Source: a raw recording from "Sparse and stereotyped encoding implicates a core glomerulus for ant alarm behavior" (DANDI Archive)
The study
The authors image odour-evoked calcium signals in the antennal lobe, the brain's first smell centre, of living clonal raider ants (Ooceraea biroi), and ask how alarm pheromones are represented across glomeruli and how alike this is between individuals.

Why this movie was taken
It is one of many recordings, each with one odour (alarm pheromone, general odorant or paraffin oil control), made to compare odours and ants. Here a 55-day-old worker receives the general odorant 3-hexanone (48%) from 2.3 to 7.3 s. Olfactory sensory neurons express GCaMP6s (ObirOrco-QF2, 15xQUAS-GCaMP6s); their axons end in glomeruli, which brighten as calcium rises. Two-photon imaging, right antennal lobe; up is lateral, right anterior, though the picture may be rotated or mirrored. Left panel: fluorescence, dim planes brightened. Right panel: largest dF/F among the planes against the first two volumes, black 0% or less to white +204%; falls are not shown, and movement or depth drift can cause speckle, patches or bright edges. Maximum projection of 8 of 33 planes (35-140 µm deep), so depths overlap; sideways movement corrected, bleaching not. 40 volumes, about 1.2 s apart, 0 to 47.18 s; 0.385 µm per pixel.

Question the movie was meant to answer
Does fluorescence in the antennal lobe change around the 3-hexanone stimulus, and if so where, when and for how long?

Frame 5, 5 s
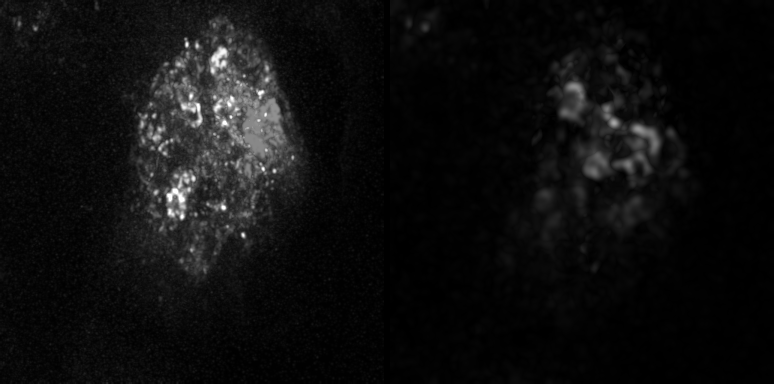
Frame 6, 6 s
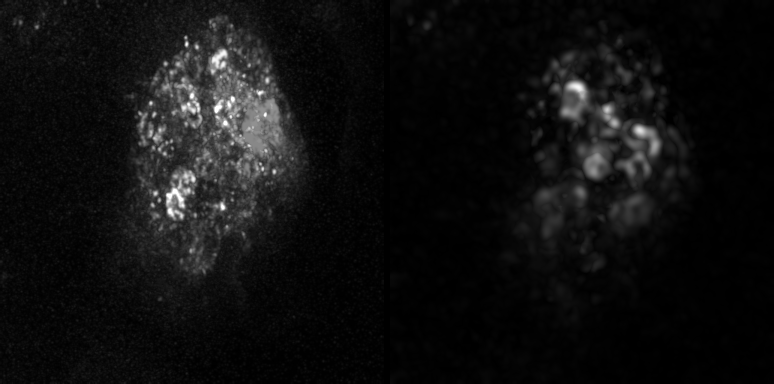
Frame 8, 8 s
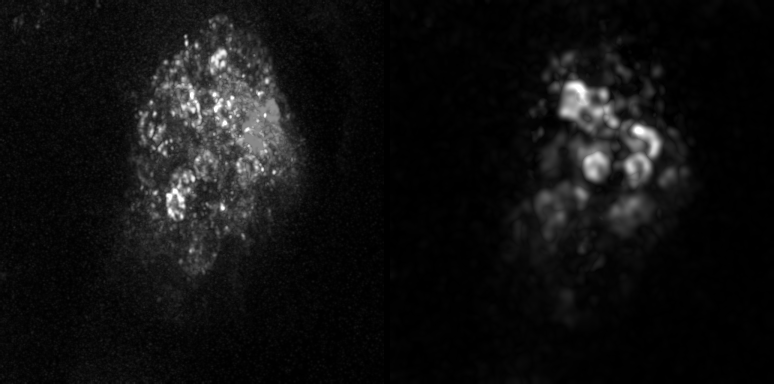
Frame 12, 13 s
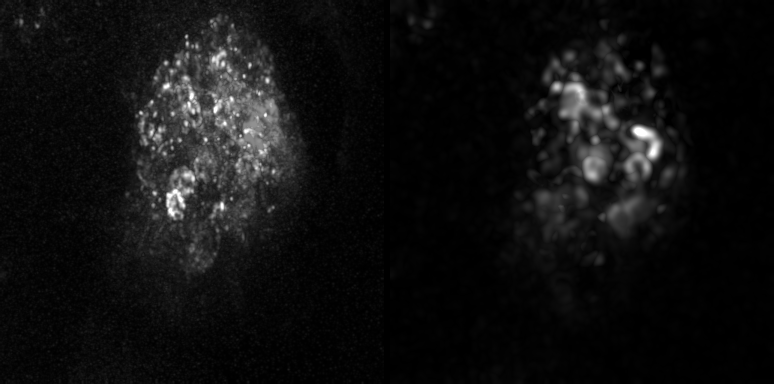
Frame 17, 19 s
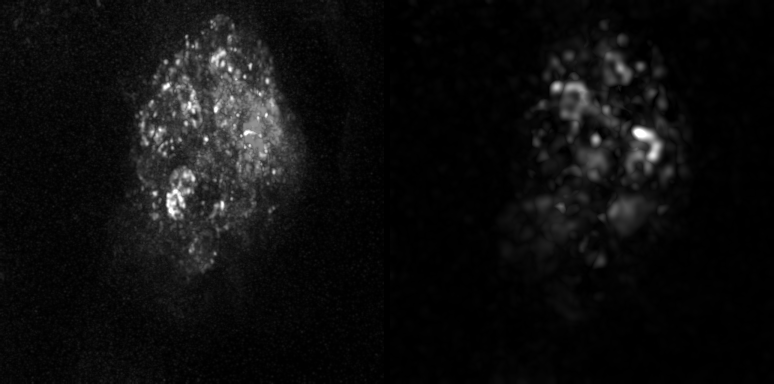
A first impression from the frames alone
One sensory input stays calcium-elevated about 40 s after a 5 s odour pulse. The band's terminals rise by 4 s, reach the top of the dF/F scale from about 12 s, and are still clearly raised at 47 s, when most other responders are faint or lost in speckle. It survives the in-register volumes near 24 s and 33-36 s, so depth drift alone does not explain it. GCaMP6s unbinding is expected to take seconds and be similar in all terminals. Inference: a sensitive receptor still detects residual 3-hexanone, the neurons fire in a prolonged after-discharge, or their terminals clear calcium slowly. My notes say a second 3-hexanone trial in this ant repeats it.

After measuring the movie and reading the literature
One smell input outlasts a brief odour puff
In one ant, in both of two trials, one curved patch of smell-neuron endings stayed bright for about 40 seconds after a five-second puff of 3-hexanone while most other strong responders faded; why it did so was not tested.

The cause could not be tested: there was no odour measurement, dilution series, antennal recording or separate raw planes. What follows is an observation in one ant, in 2 of 2 trials, with a ranked guess about why.

Sensory neurons sharing a receptor normally converge on one glomerulus, so a glomerulus that stays bright suggests persistent input through one receptor. In the main movie the curved band reaches about 200% dF/F at 11-15 s and averages 82% at 42-47 s, against 7-16% in three other strong responders. It stays above 100% until 40 s; they drop below by 10-21 s. Display clipping affects the peak, not the tail. In a second trial the same arc remains at 109%, though there another glomerulus also keeps 56%. Ethanol barely drives the band, so it shows odour dependence without testing decay.

Several measurements narrow the claim. A weak spot in the main movie is also flat. Only the top of the ring holds its signal. The fluorescence panel gives weak support: a small rise relative to the surroundings over the arc, near-baseline brightness in a small disc. The dF/F panel takes the largest value among 8 of 33 planes, so overlapping glomeruli or drift could lengthen a tail. The same arc in two trials, odour-locked onset and smooth decay through volumes that returned to register make this unlikely as the main cause, but raw planes are needed. In two other ants I could not identify the band; each has an undecaying spot of unknown identity.

Lingering odour acting on the most sensitive input is my best guess, about 50%. The band is last to fall, climbs after the pulse ends, and is first or joint first to rise. Against this, late decay constants converge only partly, the onset lead is at most one volume, and one spot in another ant rises until 35 s. Slow receptor deactivation (22%) and slow calcium clearance or indicator saturation (15%) remain.

The source paper could not be opened. Its laboratory's follow-up plots 3-hexanone time courses in six glomeruli without discussing persistence in the passages read. Glomerulus-dependent calcium outlasting odour is already known in fly sensory axons (PMC5960692), and adsorbed odour can create such tails (PMC11449909). What is left as new is an ant example with a duration of at least 40 s. Photoionisation traces, dilutions and 3D-registered planes would decide the cause.

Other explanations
1. Slow receptor deactivation or after-discharge specific to this ligand and receptor (about 22%). For: decay differs between glomeruli and, in part, still does late. Against: the same data fit residual odour unless receptors differ in steepness; no spikes recorded.
2. Slow calcium clearance, buffering or GCaMP6s saturation in these terminals (about 15%). For: highest, flat-topped and clipped signal. Against: G1, about 190% at peak, falls to 12%, though the band's true peak is unknown. No other odour drove the band enough to test it.
3. Projection, drift or edge effect as the main cause (about 10%; higher for the plateaus in the other ants). The panel takes the largest dF/F over 8 of 33 planes per pixel and hides falls, so two glomeruli or several planes could be spliced into one trace, and drift could lengthen it. For: left-panel support is weak; only one side of the ring persists. Against: same arc in two trials, odour-locked onset, smooth decay through re-registered volumes.
4. Reduced presynaptic inhibition in this glomerulus (about 3%): no test.

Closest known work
Nearest opened: PMC5960692: calcium in Drosophila ORN axons outlasts odour, differing by glomerulus and odour. Same: compartment, glomerulus dependence. Left as new: an ant, 3-hexanone, at least 40 s after a 5 s pulse.
PMC11449909 (opened): moth ORN sustained firing attributed to odour adsorbed to tubing; weak residual activity can still last over 15 min. Same: long tail and a candidate cause. Differs: pheromone, spikes.
PMC4994068 (opened): strong pulses give sustained firing in Drosophila OR22a neurons, sharpened at the terminals. Differs: measured 1.5 s after offset; here terminals stay high.
PMC2841603 (opened): Camponotus ant projection neurons return over several seconds, some with prolonged tonic responses. Differs: second-order cells, 1 s pulse.
PMC6581506 (opened): sustained ORN-terminal calcium; decay outlasting the stimulus in some PN glomeruli.
PMC4177743 (opened): minutes-long activity in snmp1 mutant flies.
PMC11265976 (opened): same species and odour.
Not opened: PMC3116233 (Montague 2011, 'supersustained'; tried) and PMC3150595 (Turner 2011, ultra-prolonged CO2 neurons); titles seen in a check. They may be closer still.

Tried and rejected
Clipping as sole cause of the tail: rejected, late frames are unclipped. Equal decay everywhere: rejected from 18 s in both trials, but at 30-47 s the gap is clear only against some sites. Drift or edge alone: judged unlikely, not excluded. Left-panel confirmation: weak or absent. Matching spots in other ants to the band: failed. Onset order as proof of sensitivity: not decisive, tied in one trial and limited by scan timing. In the other ants the spot was early (rec_15994443: 12% at 3.6 s against 1-2%), but in rec_15990879 its 21% at 2.4 s is a step that drift could give. Not possible here: 3D registration, paraffin or 3% trials, odour measurement.

